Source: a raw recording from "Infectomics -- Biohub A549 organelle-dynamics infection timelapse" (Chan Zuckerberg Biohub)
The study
The archive films live A549 human lung adenocarcinoma cells carrying fluorescent organelle reporters, uninfected or given Zika or dengue virus, on Mantis, a combined label-free and light-sheet microscope. Conditions listed with this marker are uninfected and dengue.

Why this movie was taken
It is one of 12 dengue fields (MOI 5), alongside 12 uninfected fields, collected to follow organelles over time; it was not chosen for what it shows. Top panel: fluorescence, green = TOMM20 (mitochondria). The listed viral sensor (magenta) shows only background in this well, so these cells appear to lack it, and no channel reports which cells are infected. Bottom panel: label-free phase of the same field, one plane. 50 frames, 28 min apart, 4.5 to 27.37 h after infection (taking the archive's 'hours post perturbation' as the first frame); 0.189 µm per pixel. Fluorescence is a projection that may not span the cells' whole depth, reduced in size, with gamma 0.7 and fixed contrast; the brightest parts can saturate. Bleaching, drift and focus are uncorrected. Fields of one well may overlap.

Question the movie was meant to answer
How do the mitochondria and the overall form of cells given dengue virus behave over this period, compared with uninfected cells?

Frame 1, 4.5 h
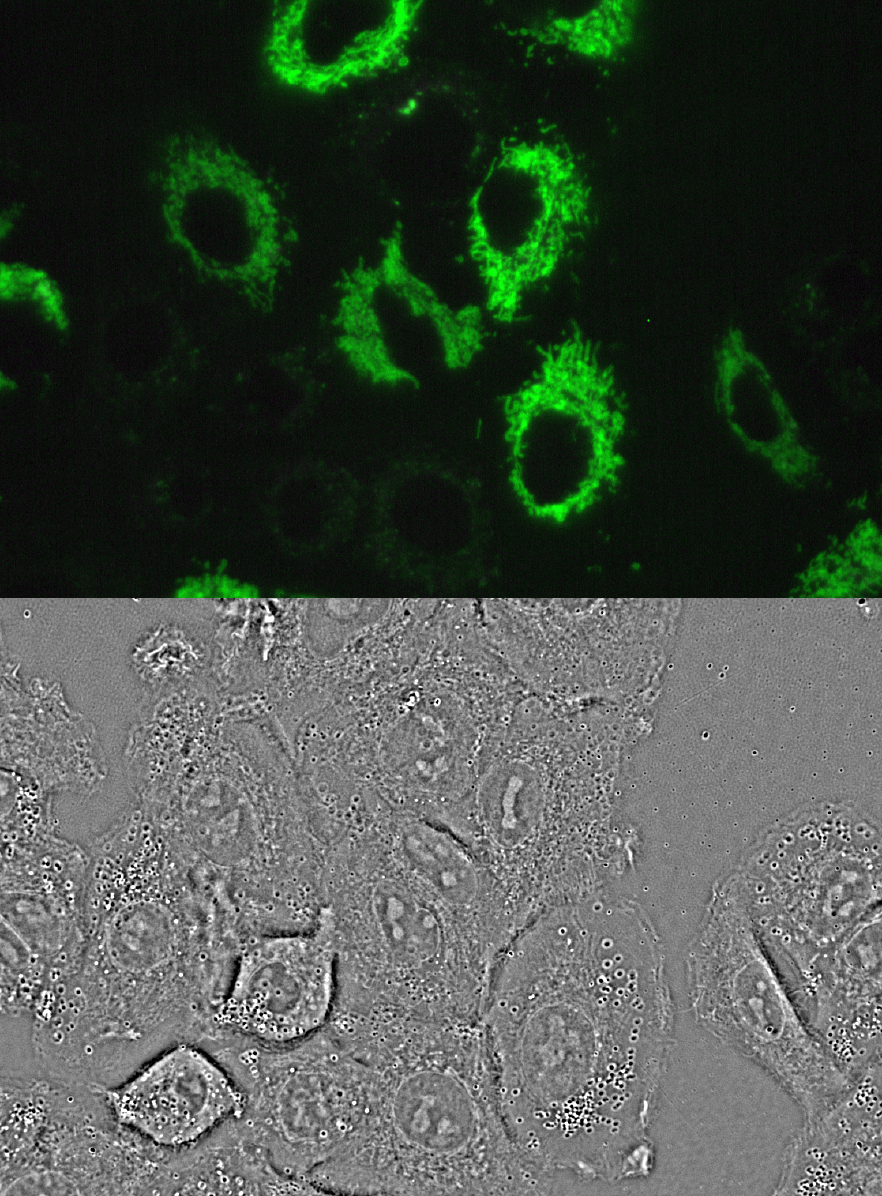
These are A549 cells, a flat epithelial line from human lung adenocarcinoma, growing as a patchy sheet with open substrate beside it. TOMM20 is an import receptor in the mitochondrial outer membrane, so its reporter outlines the organelles but does not measure their membrane potential or respiration. Mitochondria normally move on microtubules and balance fusion against Drp1-driven fission.

Dengue is a positive-strand RNA virus that replicates on remodelled ER, which touches mitochondria. In other work, it has been reported to elongate mitochondria by suppressing fission, and also to cleave the fusion proteins MFN1 and MFN2, including in A549 cells (PMC4696832), so either longer or shorter forms are plausible here. At 4.5 h, particles have probably entered and first translation may be under way, but nothing here identifies infected cells.

The mitochondria look healthy: short to medium tubules crowd around each nucleus, with single threads fanning outward in the large flat cell. Beside the brightest cells, two neighbouring cells with adjacent nuclei, perhaps sisters, each gather their mitochondria into a dense lobe on one nuclear side. Reporter level differs greatly, and several cells are almost dark, so only some can be followed. By phase, nuclei are intact with prominent nucleoli, and many cells hold refractile granules, probably lipid droplets or vesicles. Most cells are well spread; two are compact and thicker, perhaps contracted or poorly attached, with no established link to virus.

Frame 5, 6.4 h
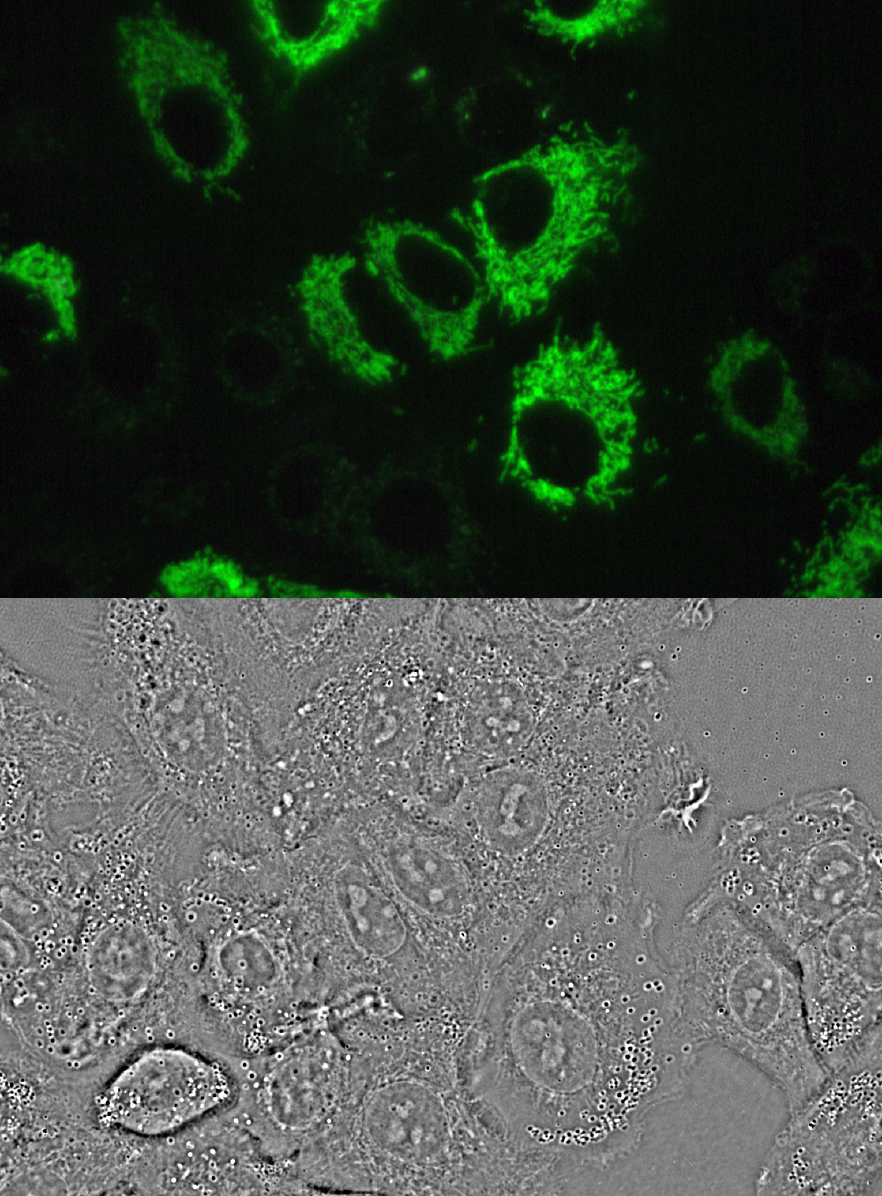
A weakly labelled cell completes mitosis, showing that the cell cycle continues in at least this cell after virus exposure. Its nucleoli fade at 5.0 h, it balls up by 5.4 h, held to the substrate by retraction fibres, flattens into two halves along a dark cleft by 5.9 h, and by 6.4 h leaves two neighbouring nuclei with nucleoli. Sparse TOMM20 puncta lie near both, so each daughter probably inherited mitochondria.

One of the two compact cells spreads back into the sheet while the other stays contracted. That first shape was therefore reversible, probably reflecting actomyosin and adhesion dynamics rather than death.

Of the two adjacent cells with one-sided mitochondria, one sends thin tubules around the far side of its nucleus, first as separate pieces and then as a nearly closed ring, while its neighbour keeps a crescent. In the bright cell beside them, tubules fan outward. Microtubule transport and cell spreading could explain both, and I see no widespread fragmentation or swelling, nor a clear dengue effect.

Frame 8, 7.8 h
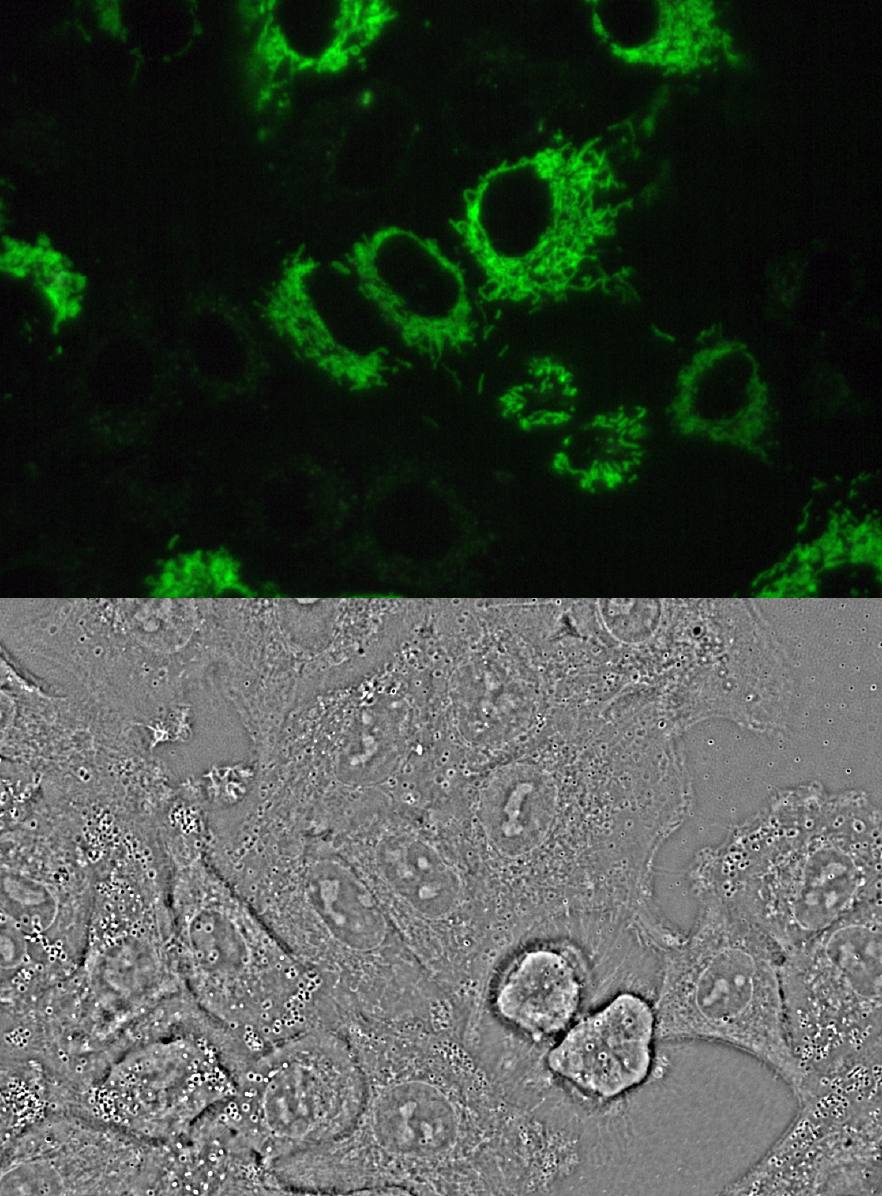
The large, flat, brightly labelled cell divides and passes its mitochondria to both daughters. At 6.8 h they still ring an intact nucleus. By 7.3 h the cell has pulled in its margins, its nuclear outline is no longer visible by phase and mitochondria protrude into the former nuclear space, fitting nuclear envelope breakdown. By 7.8 h two rounded daughters sit side by side over fine retraction fibres, so chromosome segregation and furrowing took less than about half an hour.

Each daughter holds short rods around a dark centre, probably the chromosomes. In other cells, mitotic CDK1 activates Drp1 and splits the network for sharing; that could explain the short forms here without invoking dengue, though rounding also compacts the organelles.

Nearby interphase cells keep tubular networks. The second compact cell begins to relax by 7.8 h, its nucleus showing through, but it keeps a thickened edge, so its contraction is only partly reversed. A labelled cell at the sheet's border crawls out of the field, exposing substrate behind it.

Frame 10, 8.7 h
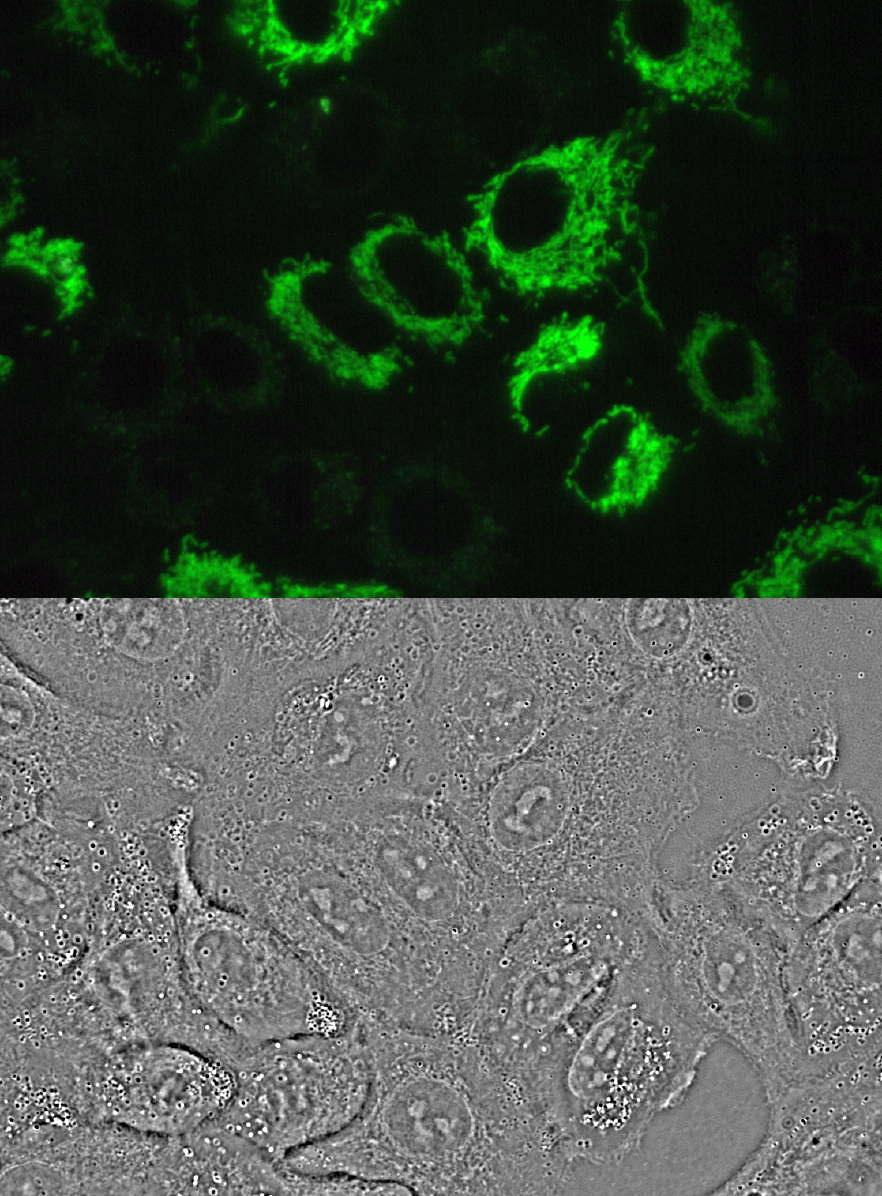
The daughters of the labelled cell are leaving mitosis and rebuilding interphase order. By 8.2 h they have already respread from rounded bodies into flat cells, so re-adhesion took less than about half an hour. By 8.7 h each has a clearly outlined nucleus with nucleolus-like bodies, fitting reassembly of the nuclear envelope and resumed ribosome production.

Their mitochondria go from scattered rods to a dense mass mostly on the side of the nucleus away from the sister, where the inherited centrosome probably lies and dynein could gather them along new microtubules. In the lower daughter, refractile granules collect on the same side, while a thin chain of short mitochondria lines the opposite nuclear edge. The short forms were therefore at least partly mitotic, though crowding hides whether the network has re-fused.

The bright interphase neighbour extends a long, thin tubule toward the sheet's edge, so I see no general fragmentation. Spreading cells close the gap at the upper left, while granular cells at the lower left show thickened, contracted margins of uncertain cause.

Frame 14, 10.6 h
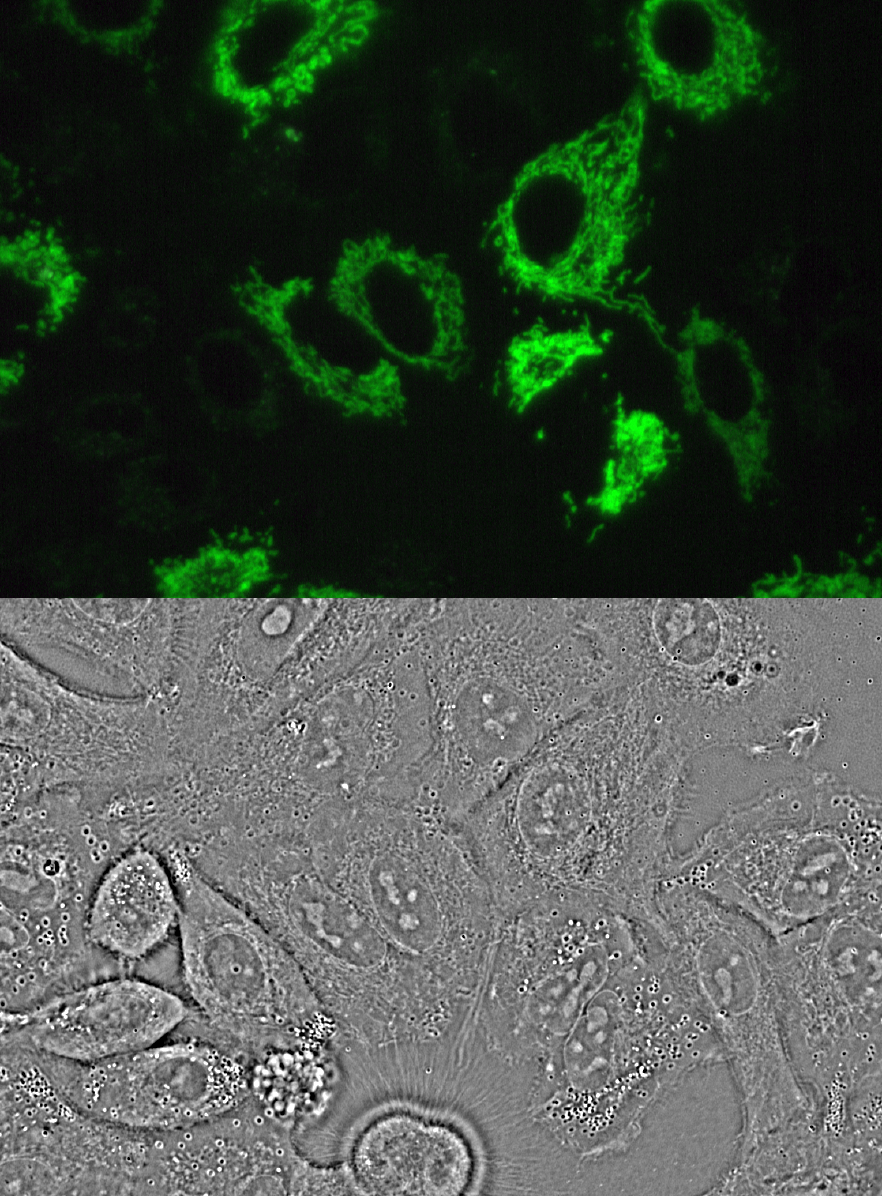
One cell dies while at least two others divide, and contracted shape did not predict which. The granular cell that kept a thickened margin survives; its flatter neighbour, still spread at 8.7 h, draws in to a spiky outline by 9.2 h, erupts into blebs by 9.6 h, then shrinks to a persistent cluster of vesicle-like bodies. This fits apoptosis, in which caspases activate ROCK-driven actomyosin contraction. The cell lacks usable TOMM20 signal and its infection is unknown, so I cannot blame dengue.

Close by, a teardrop-shaped cell becomes two blebbing bodies by 10.1 h, then two smooth, compact cells by 10.6 h. That recovery favours cytokinesis with transient cortical blebbing over death. The large, weakly labelled cell nearby is still flat at 9.6 h, retracts by 10.1 h and is rounded and cleft over radiating retraction fibres by 10.6 h, probably another division.

The earlier labelled daughters keep mitochondria polarised on their outer sides. The thin chain in the lower daughter breaks into isolated rods and largely disappears, perhaps by transport toward the main mass. Their bright interphase neighbour streams long tubules into narrowing extensions, without general fragmentation.

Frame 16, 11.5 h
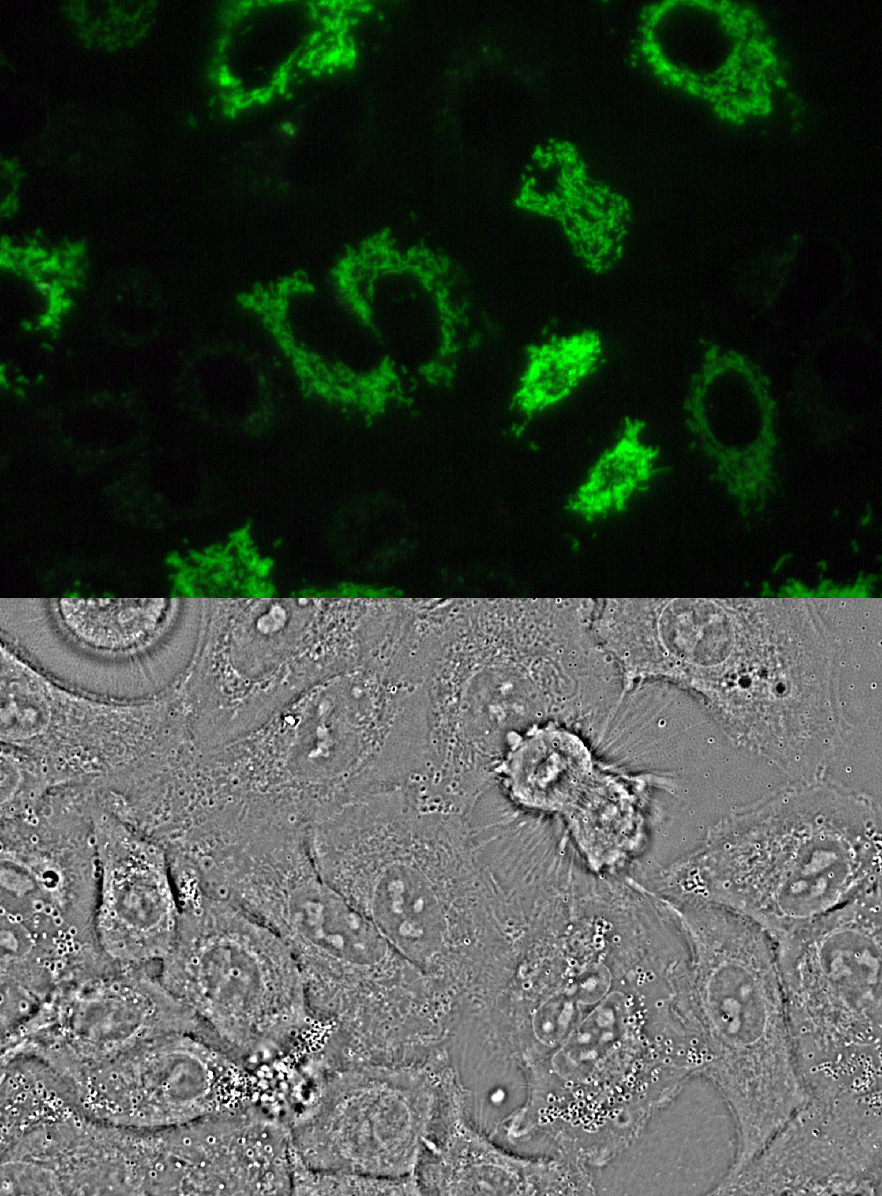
The bright interphase cell with the long tubules now divides, becoming the second well-labelled mitosis. By 11.0 h its extensions have withdrawn and the streaming tubules are replaced by a dense tangle of shorter ones, with a few puncta over the nuclear area and a nuclear outline hard to find by phase, fitting late prophase or prometaphase. By 11.5 h a furrow pinches it into two blebbing lobes over retraction fibres. Short rods fill both lobes and still run through the waist, so inheritance looks spread rather than targeted. The shortening came with mitotic entry, probably through CDK1-driven fission, and needs no viral cause.

The cleft cell at the lower edge has become two spread cells, confirming division, and the teardrop pair also flattens. Another cell rounds up at the upper left, probably entering mitosis.

A sharp border now separates the paired nuclei, supporting two cells; the strand of mitochondria between them breaks and their ring opens. The earlier daughters keep compact mitochondria, and the dead cell's fragments remain uncleared.

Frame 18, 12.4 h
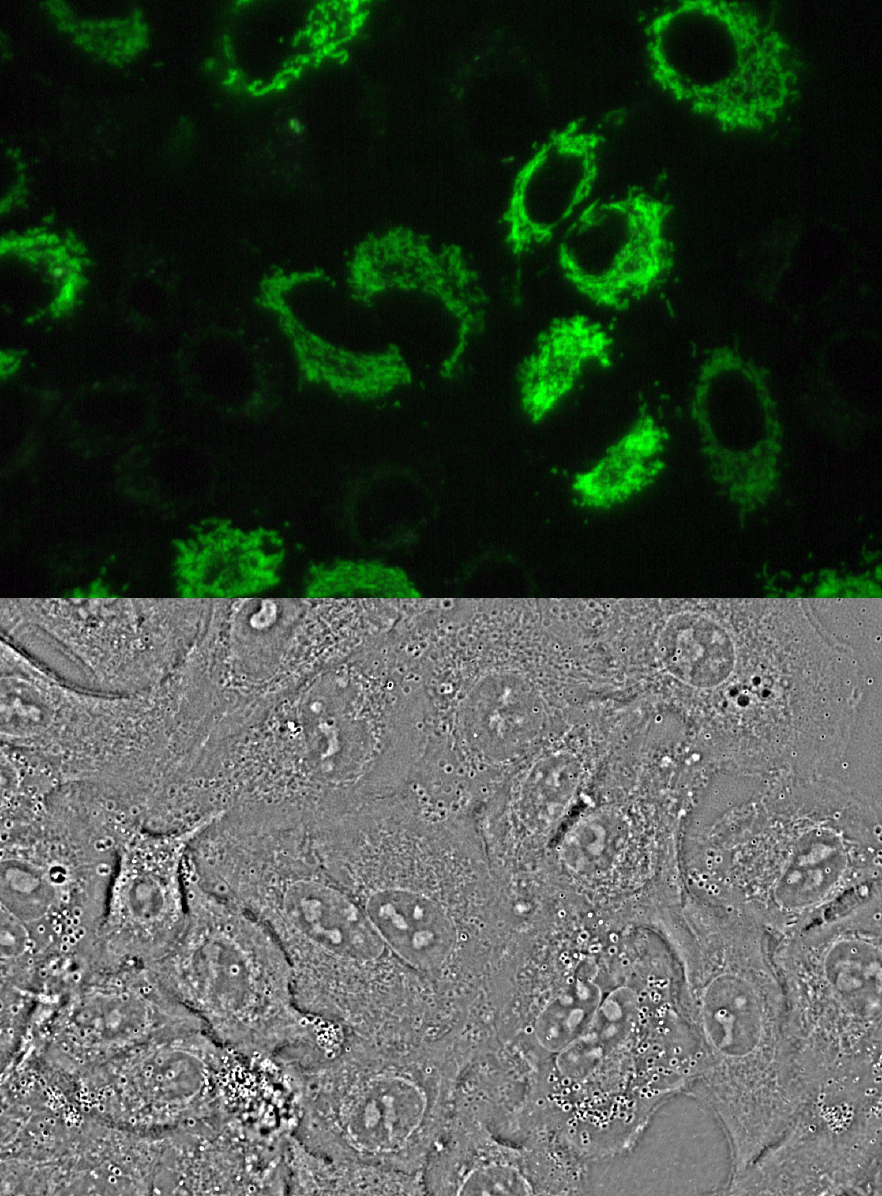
The second well-labelled cell completes division and its daughters quickly rebuild interphase order. By 12.0 h both have flattened and each surrounds a dark nuclear space with mitochondria; by 12.4 h phase shows nuclei with nucleoli and a dark cleft between the sisters. Longer tubules trace the nuclear edges, fitting re-fusion as mitotic Drp1 activity falls, though spreading also makes tubules easier to see. The rounded labelled cell at the field's edge has respread by 12.4 h; it probably divided too, but any sister lies out of view.

The daughters of the first division stay tightly pressed together. Each has one outlined nucleus, the upper one deeply lobed, and each keeps its mitochondrial mass and many of its granules on the side away from its sister. This mirror layout fits two cells, each organised by its own centrosome. No membrane can be made out between the touching nuclei, so a late failure of cytokinesis is not strictly excluded; infection cannot be inferred.

The paired interphase cells also clear mitochondria from their facing nuclear sides, leaving opposed crescents. Centrosome-directed transport probably contributes. Tubules persist, without general fragmentation.

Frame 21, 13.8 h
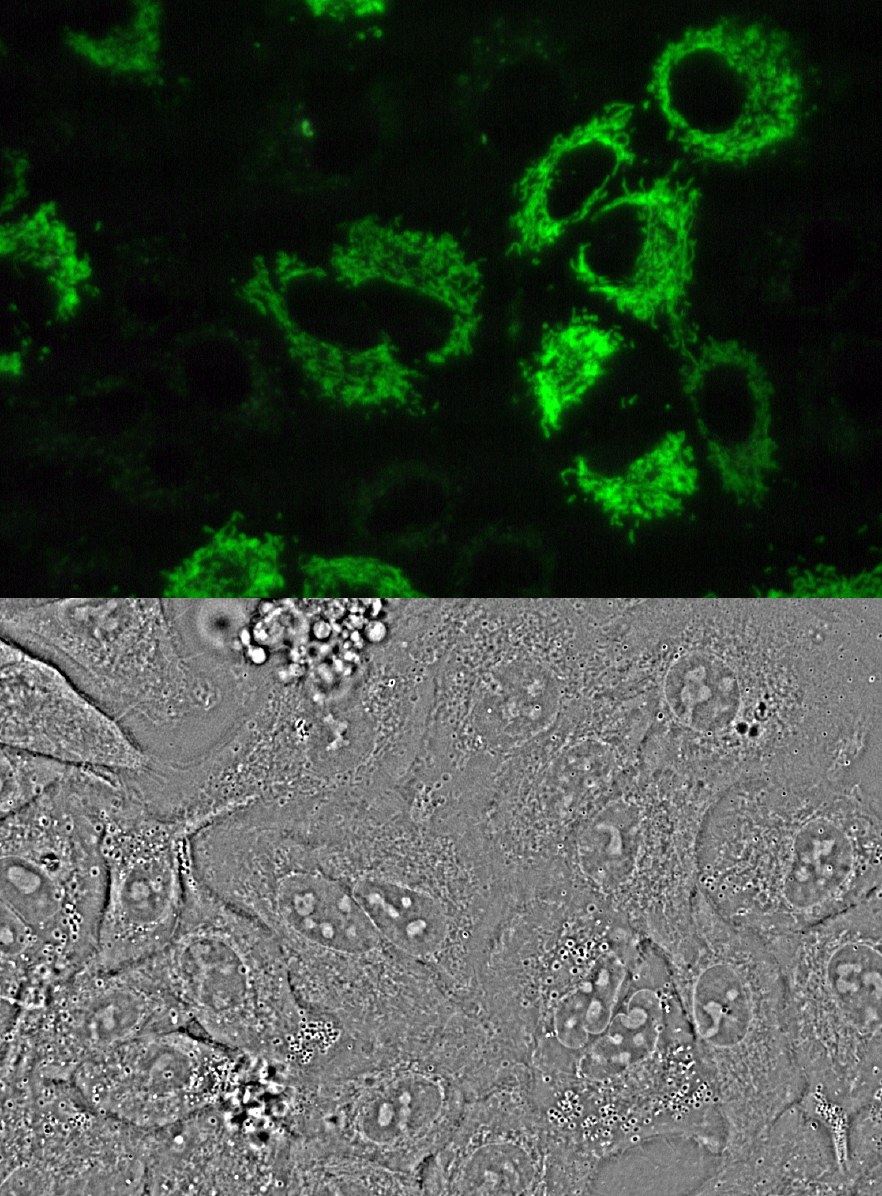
The labelled cell at the upper edge abruptly contracts and blebs between 13.4 and 13.8 h: its fine mitochondrial tubules disappear from the spread margin, leaving a compact TOMM20 patch beside a cluster of refractile blebs. Apoptotic actomyosin contraction is likely, but part of the cell is out of view and earlier blebbing cells recovered after division, so its fate is open. Dengue cannot be assigned as the cause. A nearby cell at the sheet's edge also pulls into a thick-edged wedge over retraction fibres, perhaps rounding to divide or losing adhesion.

The second division's daughters continue flattening, and their dark cleft fades. Long tubules line the nuclei, and one daughter sends a thin strand toward a dim neighbour, supporting post-mitotic network recovery.

In the first division's daughters, the mitochondrial masses loosen and one wraps partway around its nucleus. Their two nuclei remain closely apposed, the upper one still lobed, with granules and mitochondria on their outer sides, as expected of two pressed sisters, though no membrane between them is resolved.

